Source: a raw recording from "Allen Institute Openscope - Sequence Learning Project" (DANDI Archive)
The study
Head-fixed mice on a running wheel passively watch three 2 s greyscale natural movie clips (A, B, C) while a multi-plane two-photon microscope images four visual cortical areas at two depths each. Random-order sessions come before and after training in the fixed order A-B-C. The study asks whether cortical neurons come to predict a learned sequence, and whether this is common to several areas.

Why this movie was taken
It is one recording of many, not chosen for its content. Awake male mouse 683238 (102 days, Cux2-CreERT2;Camk2a-tTA;Ai93) has 2 earlier training sessions on record; this is repeats 19-29 of 500, 2 min into the session. Area PM, 167 µm deep; GCaMP6f in upper-layer excitatory neurons brightens when a cell fires. Left: fluorescence. Right: dF/F against each pixel's median in this clip, 0% (black) to +24% (white); decreases are not shown. Clips run back to back: C from 0.8 s, A from 2.8 s, B from 4.8 s, then every 6 s each. Mean running speed is 0 cm/s throughout. 142 frames, about 0.42 s apart (4 raw frames averaged), 0-59.32 s; 1.16 µm per pixel. Motion-corrected, cropped, shrunk and smoothed; flickering speckle is noise.

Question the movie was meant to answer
Does fluorescence change in this field during the repeated sequence, where and when, and is any change related to particular clips?

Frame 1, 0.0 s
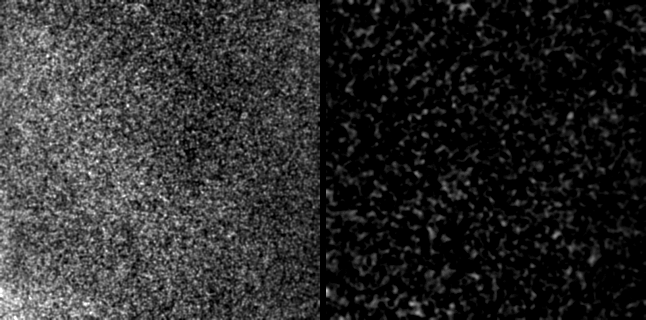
The tissue is upper layer 2/3 of area PM, a higher visual area medial to V1, where Cux2-lineage excitatory neurons lie among a dense neuropil of dendrites and axons, much of it from labelled cells in and around this plane. When a neuron fires, calcium enters through voltage-gated channels and binds GCaMP6f, which brightens within about a tenth of a second and fades over several tenths, so a brief burst should fill only one or two of these averaged frames. Layer 2/3 cells usually fire sparsely, held down by local inhibition. PM receives input from V1, thalamus and other cortical areas, so its cells could follow clip content or, after two training sessions, carry some expectation of which clip comes next.

The mouse is still, and by the cycle timing clip B is in its last second before C. The population looks quiet: no cell body stands out in raw fluorescence, and dF/F shows only weak, scattered speckle, with one slightly denser patch below the centre that may be chance. The stronger baseline along one side and in its lower corner probably reflects uneven labelling, neuropil or illumination rather than firing. Low signal could hide weak responses, so only compact rises that persist or recur with a clip will be convincing.

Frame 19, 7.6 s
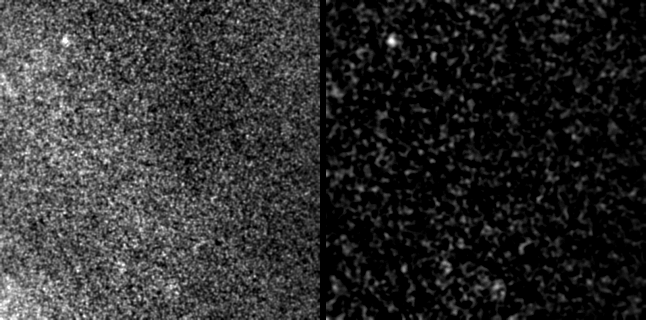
A few neurons are now firing in brief, sparse bursts, and one near the centre of the field has fired at nearly the same point of two B clips. It lights up as a small compact source at 0.4 s, 1.6 s into B, and is faintly back in the same place at 6.7 s, 1.9 s into the next B. A source near the upper edge also peaks at 0.4 s and fades into C, while another, close to the field border, peaks as C begins. During C a larger profile cut by the border brightens, and far from it a fainter ring appears, probably a pyramidal soma whose GCaMP6f fills the cytoplasm around a dark nucleus. All have faded by late C. From 0.6 to 1.4 s into A, a compact source on the more strongly labelled side fires, joined briefly by another lower down.

Now, 0.8 s into the next C, the ring-shaped cell is active again at the same place and nearly the same clip time, which hints at drive by clip content. The upper source is bright too, but last time it peaked in late B, so it is not locked to one moment. The border-cut cell has not clearly repeated. Two cycles cannot exclude chance, and the fixed order cannot separate content from expectation.

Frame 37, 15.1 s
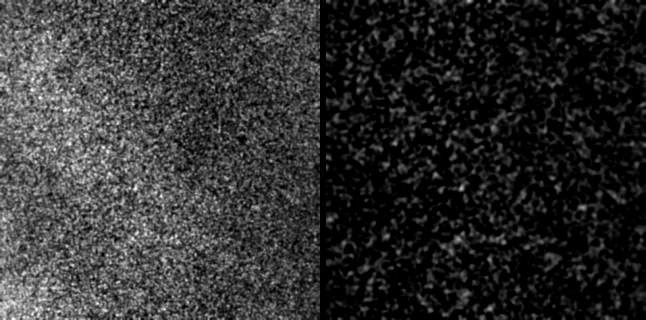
The neuron near the centre fires late in B for the third cycle running, while other cells stay sparse and variable. Its source builds at 12.2 s and peaks at 12.6 s, 1.8 s into B, in both raw fluorescence and dF/F, at the place where it lit up in the two earlier B clips, so chance is becoming a poor explanation. Late-B content or anticipation of C would both fit. It is gone within two frames, as expected when GCaMP6f reports a short burst.

Late in the second C, the small source near the field border fires again, peaking at 8.4 s, about 1.6 s into the clip; it had peaked at clip onset in the first C, so its timing is loose. At 0.4 s into A the source on the strongly labelled side returns weakly in its earlier place, and then the field is quiet. At 0.7 s into the third C a source lights up just inside the border, about 15 µm from the border-cut profile, perhaps a neighbour or another part of the same cell. The ring-shaped cell does not clearly fire this time, which weakens its C link.

The field-wide rise in speckle during B and early C is about equally large in dim and bright tissue, and also over a vessel, so it is probably screen light reaching the detector rather than neuropil firing.

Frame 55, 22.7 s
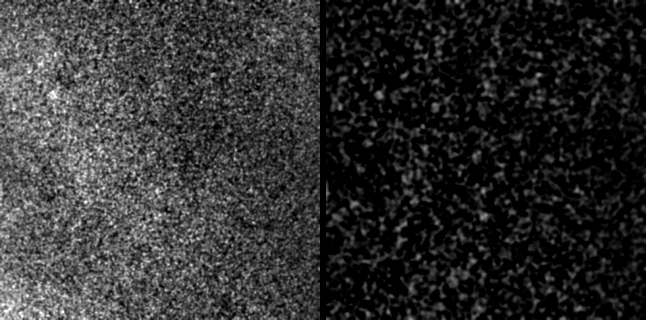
Two neurons now fire in turn around the passage from B to C. The central cell brightens 1.7 s into B, at 18.5 s, in the same place as in the three earlier B clips, so its late-B firing is holding across every cycle so far. As it fades, the neuron cut off by the field border lights up about 0.1 s into C, stays bright through 1.8 s and leaves only a trace in A. It sits where the border-cut profile lay in the first C. A single burst would largely fade from GCaMP6f within that time, so the cell probably fired repeatedly. Its early rise does not exclude a response to C: movie responses in AM and PM lag the image by about 0.09 s (PMC10619982), and each averaged frame spans 0.4 s. Late-B drive or spontaneous firing also remains possible.

The source on the strongly labelled side that fired in the first two A clips is silent in the third and fourth. In the fourth A a different small source lights up weakly about 23 µm from it, from 0.6 s into the clip until A ends, perhaps a neighbouring soma or dendrite. The diffuse rise during B again outlines no cells and fits screen light.

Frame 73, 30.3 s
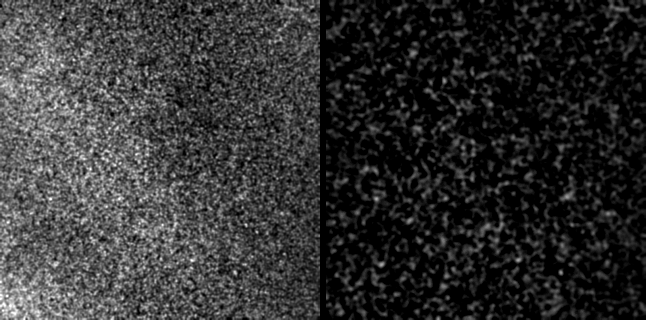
Different neurons now take their turns in different clips, each where it has fired before. The central cell lights up 1.6 s into B and is still visible as C begins, its fifth late-B response in five B clips. The border-cut neuron follows about 0.4 s into C, in raw fluorescence and dF/F, and is largely gone by 0.8 s, so its response is much shorter than in the previous C. GCaMP6f would clear that fast after a short burst.

During the following A, the source on the strongly labelled side fires again in its place from the first A, first weakly at 27.3 s and then clearly at 28.2 s, about 0.5 and 1.4 s into the clip, after two A clips without it. Its timing overlaps that of the first A, giving a first real hint of A drive with misses. Nearby, a small source lights up at the start of this A, perhaps another soma or dendrite. A missed response need not mean silence: in this mouse line, population imaging misses most single spikes and many pairs (PMC8060029). C and A content could drive these cells through V1 or other inputs, but the fixed order leaves expectation open. The diffuse rise in B and early C outlines no cells.

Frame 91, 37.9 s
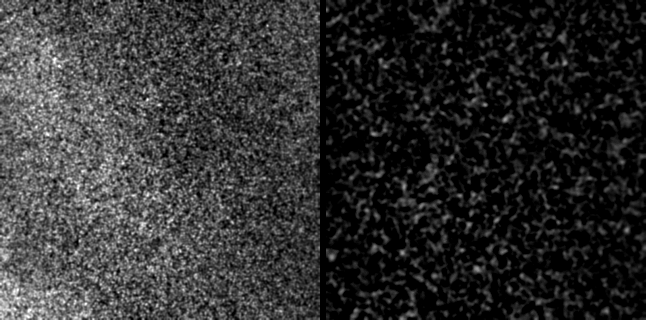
The central cell keeps its late-B timing, firing 1.9 s into one B and 1.7 s into the next, and at 36.6 s its source looks partly ring-like, perhaps a pyramidal soma with a dark nucleus. With seven matches in seven B clips at the same place, and almost nothing from it elsewhere, chance is now unlikely; late-B content or learned anticipation of C would both produce this.

Early in the sixth C, the source just inside the lower edge brightens in raw fluorescence and dF/F from 0.3 to 0.7 s and is gone by 1.1 s. It lies where the ring-shaped cell fired in the first two C clips and at a similar clip time, so this is probably the same soma, driven by C on some trials and not others. It is not clearly back in the seventh C. The border-cut cell is silent in both of these C clips, so its C link weakens. In A, the strongly labelled side shows only traces. Spike failures, or responses too small for GCaMP6f to show at this resolution, could explain the misses. Speckle rises across the field early in B without outlining cells, as expected of screen light.

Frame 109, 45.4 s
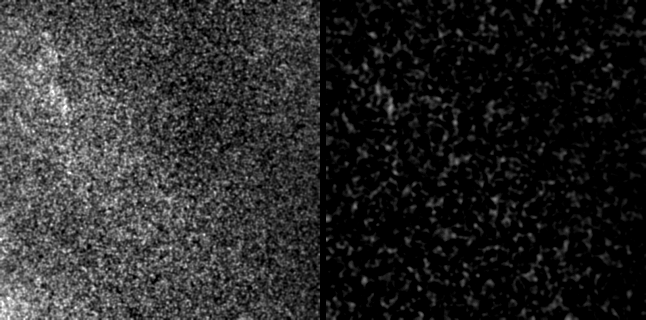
A neuron or dendrite on the more strongly labelled side fires early in A, producing this interval's strongest activity. From about 0.3 to 1.0 s into A its compact profile is bright in raw fluorescence and dF/F, with a weaker spot nearby that could be another process of the same cell. By 1.5 s only a trace remains, consistent with GCaMP6f clearing calcium after a short burst. It lies about 23 µm from the source that fired in the first, second and fifth A clips, in the place of the weak source seen in the fourth, so it is probably a neighbour.

At the turn from B to C the central cell lights up again, weaker and slightly later than usual, which extends its late-B pattern to an eighth clip. About 0.4 s into C the ring-shaped cell near the lower edge follows, at its usual clip time. C is quiet by 1.4 s.

Now, 0.6 s into the next A, a weak elongated rise lies between the two sources on the strongly labelled side, probably parts of both cells or their dendrites starting to respond. The diffuse rise mid-B again outlines no cells.

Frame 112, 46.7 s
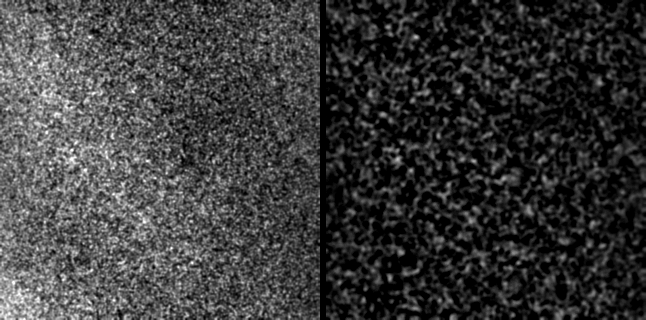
The main A-active source on the strongly labelled side fires again within this A clip, giving its A link more support. The elongated rise 0.6 s into A is indistinct by 0.9 s, but at 46.2 s, about 1.4 s into A, a brighter, compact source appears in both raw fluorescence and dF/F, and is gone by 1.8 s. It lies where a source fired in the first, second and fifth A clips, and at the clip time of the clear event in the fifth. This rise and fall fits GCaMP6f reporting a short burst, and makes a focus shift unlikely. The strong event early in the previous A came from its neighbour, about 23 µm away, so the two need not share timing.

At 45.8 s, a rounded source far away in the dimmer tissue also lights up, probably a soma, and fades by the next frame. As A ends, speckle rises equally across the field without outlining cells, so it probably reports screen light rather than neuropil activity.

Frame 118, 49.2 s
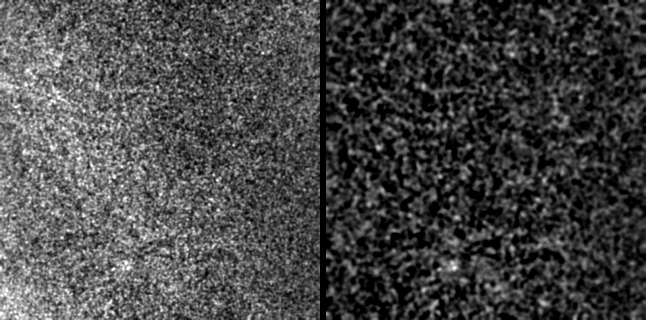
Several neurons or dendrites fire in turn through B, making this one of the busier B clips. On the strongly labelled side, a compact source is bright 0.6 s into B in both raw fluorescence and dF/F, dims at 1.0 s, recovers at 1.4 s and fades as C begins. GCaMP6f would decay steadily after one burst, so the cell probably fired at least twice. It lies where the neighbouring source fired in the seventh A, not where the main A-active source lies, so this neighbour's firing spans clips while the A link of the main source is untouched.

At 48.3 s, 1.4 s into B, the central cell lights up and fades over the next frames, its ninth late-B response in nine B clips. B content or anticipation of C could drive it, but chance is an unlikely explanation by now.

As C starts, a patch in the lower part of the field appears weakly and is slightly brighter by 0.3 s, probably a soma or dendrite. Its early onset leaves little time for C drive, though frame averaging blurs this. The accompanying field-wide speckle outlines no cells and is probably screen light.

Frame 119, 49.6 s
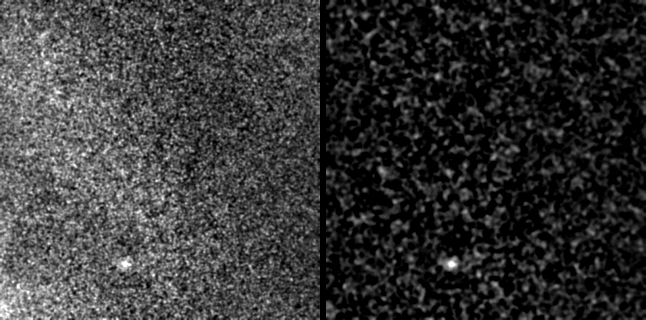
One neuron in the lower part of the field keeps firing into C. The patch that was weak and grainy 0.4 s into the clip is now, at 0.8 s, a bright compact core with a fainter surround in both raw fluorescence and dF/F. Field-wide speckle falls over the same step, probably because less screen light reaches the detector, so a general brightness change cannot explain the rise. GCaMP6f peaks quickly after a single short burst, so a signal still climbing across three averaged frames probably means continued or accelerating spiking. The source is probably a soma cut near its top or bottom, since no dark nucleus shows, though a thick dendrite is possible.

The strongest signal now falls within C, so clip content could be adding to the drive, but the weak rise at clip onset still allows late-B input, expectation or spontaneous firing. No earlier C shows a clear match at this place, so this single event does not establish a C preference.

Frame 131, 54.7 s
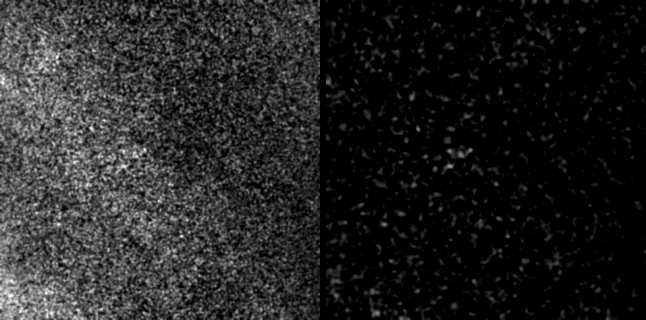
The central cell is probably firing again late in B, the tenth B clip of ten to show activity at its place and the most consistent clip-timed response in this field. It is weak this time: a faint rise at 54.2 s and a small, broken cluster 1.7 s into B, perhaps the rim of a soma. Field-wide light is low at that moment, so a general brightness rise cannot explain it. Late-B content or anticipation of C would both fit.

The lower cell that fired into C fades to a weak remnant within 0.4 s and is silent by 1.5 s, so its spiking had stopped and GCaMP6f had cleared. On the strongly labelled side, the main A-active source builds from 0.8 s into A, is bright at 1.2 s and gone by the start of B, close to its timing in the previous A. It was its neighbour, not this source, that fired in the last B, so the A link gains support. Early in B, another lower source lights up briefly where one fired in the first A, so that one is not tied to A. The speckle rise mid-B outlines no cells.

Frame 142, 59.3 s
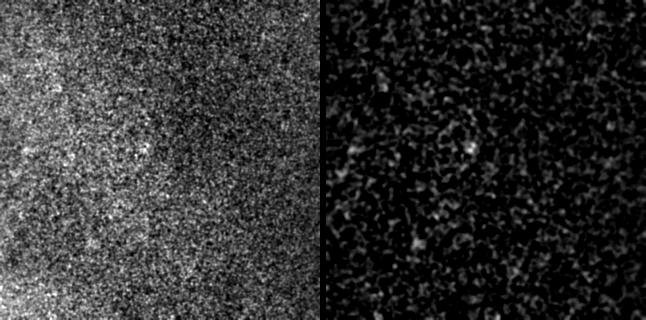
The main A-active source on the strongly labelled side fires strongly early in A, the strongest event of this interval. Its compact profile is bright in raw fluorescence and dF/F from 0.3 to 1.1 s and only a trace by 1.5 s, as expected if GCaMP6f reports a burst or several spikes followed by calcium clearance. It has now fired clearly or weakly in six of the ten A clips and in no B or C clip. Its onset moves within the clip, so content may drive it on some trials more readily than on others.

Earlier, about 1 s into C, the border-cut neuron fires briefly again after four C clips without it, so its C link is loose but not lost. As B begins, a source near the centre brightens and is stronger 0.4 s in. It lies about 10 µm from the late-B cell, so it is more likely a neighbour or another process than the same cell, and the late-B timing is not clearly broken. A small source below it lights up again, where one fired early in the last B. The field-wide speckle rise outlines no cells.

Over this minute, firing in PM stays sparse, but a few cells keep returning in the same clip. The fixed order alone cannot separate content from expectation.

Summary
In upper layer 2/3 of PM, Cux2-lineage excitatory neurons integrate V1, thalamic and other cortical input under strong local inhibition. Spikes let calcium in, and GCaMP6f reports a short burst for only a frame or two. The mouse sat still, and most of this population stayed quiet, but a few cells returned in the same clip. A central cell lit up late in all ten complete late-B periods (from 0.4 s to 54.7 s, weakly at 6.7, 36.6 and 54.7 s). A source on the strongly labelled side fired only in A, in six of ten clips (3.4-4.2, 9.2, 27.3-28.2, 46.2, 52.1 and 57.2-58.0 s). A ring-shaped soma fired early in C (1.3, 7.1-7.6, 31.1-31.5 and 43.3 s). A border-cut cell fired in C at 0.8-1.7, 18.9-20.6, 25.2 and 55.9 s but missed others. Further sources fired once or in varying clips, among them a neighbour of the A-active source (39.1 and 47.5 s) and a lower cell that climbed into C (48.8-49.6 s). Silence usually followed within 1-2 s, consistent with spiking stopping and calcium clearing.

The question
Yes: fluorescence changes locally, briefly and partly in step with particular clips. The late-B cell is the best supported, since no randomly tested place came close to matching it cycle after cycle; the A-active source and the ring-shaped cell in C follow, with missed trials. The border cell is looser. Misses may hide real spikes: in mice including this line, population imaging detects only a minority of single spikes and pairs (PMC8060029). The fixed order here cannot separate content from prediction, but a recording of the same mouse and field the next day, with clips in random order, helps. There the ring-shaped cell fired in all six C clips and the A-active source in all ten A clips, one of them weakly, after various preceding clips. The central cell fired late in both complete B clips, one followed by B and one by A. Clip content is therefore probably enough to drive these cells, as in the movie-tuned majority of AM and PM neurons in other work (PMC10619982). Two B clips after training are few, so a learned contribution is not excluded.

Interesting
1. Diffuse dF/F rises follow the clips: high from about 0.5 s in B and early in C, low in A; clip timing explains about 60% of their variance. They add nearly the same amount in dim tissue, bright tissue and over a vessel, and the time course recurs in PM of another mouse (correlation 0.93). Screen light reaching the detector is the likely cause (fairly high confidence), with any neuropil response hidden beneath. Test by comparing with clip luminance and recording with the laser blocked.

2. The late-B cell fires just before C in every cycle, which looks like anticipation, yet it also fired late in B when A followed in the random-order recording. A feature late in B is the simpler cause (moderate confidence). Compare its response size and latency over 500 repeats and in random-order sessions before and after training.

3. The A-active source and its neighbour lie about 23 µm apart. Here they fired mostly on different trials, and the neighbour also fired in B (47.5 s); the next day both responded in A. They could be two cells sharing input, or a cell and nearby dendrites. Low confidence. Trace both in a z-stack and test their trial-to-trial correlation over 500 repeats.

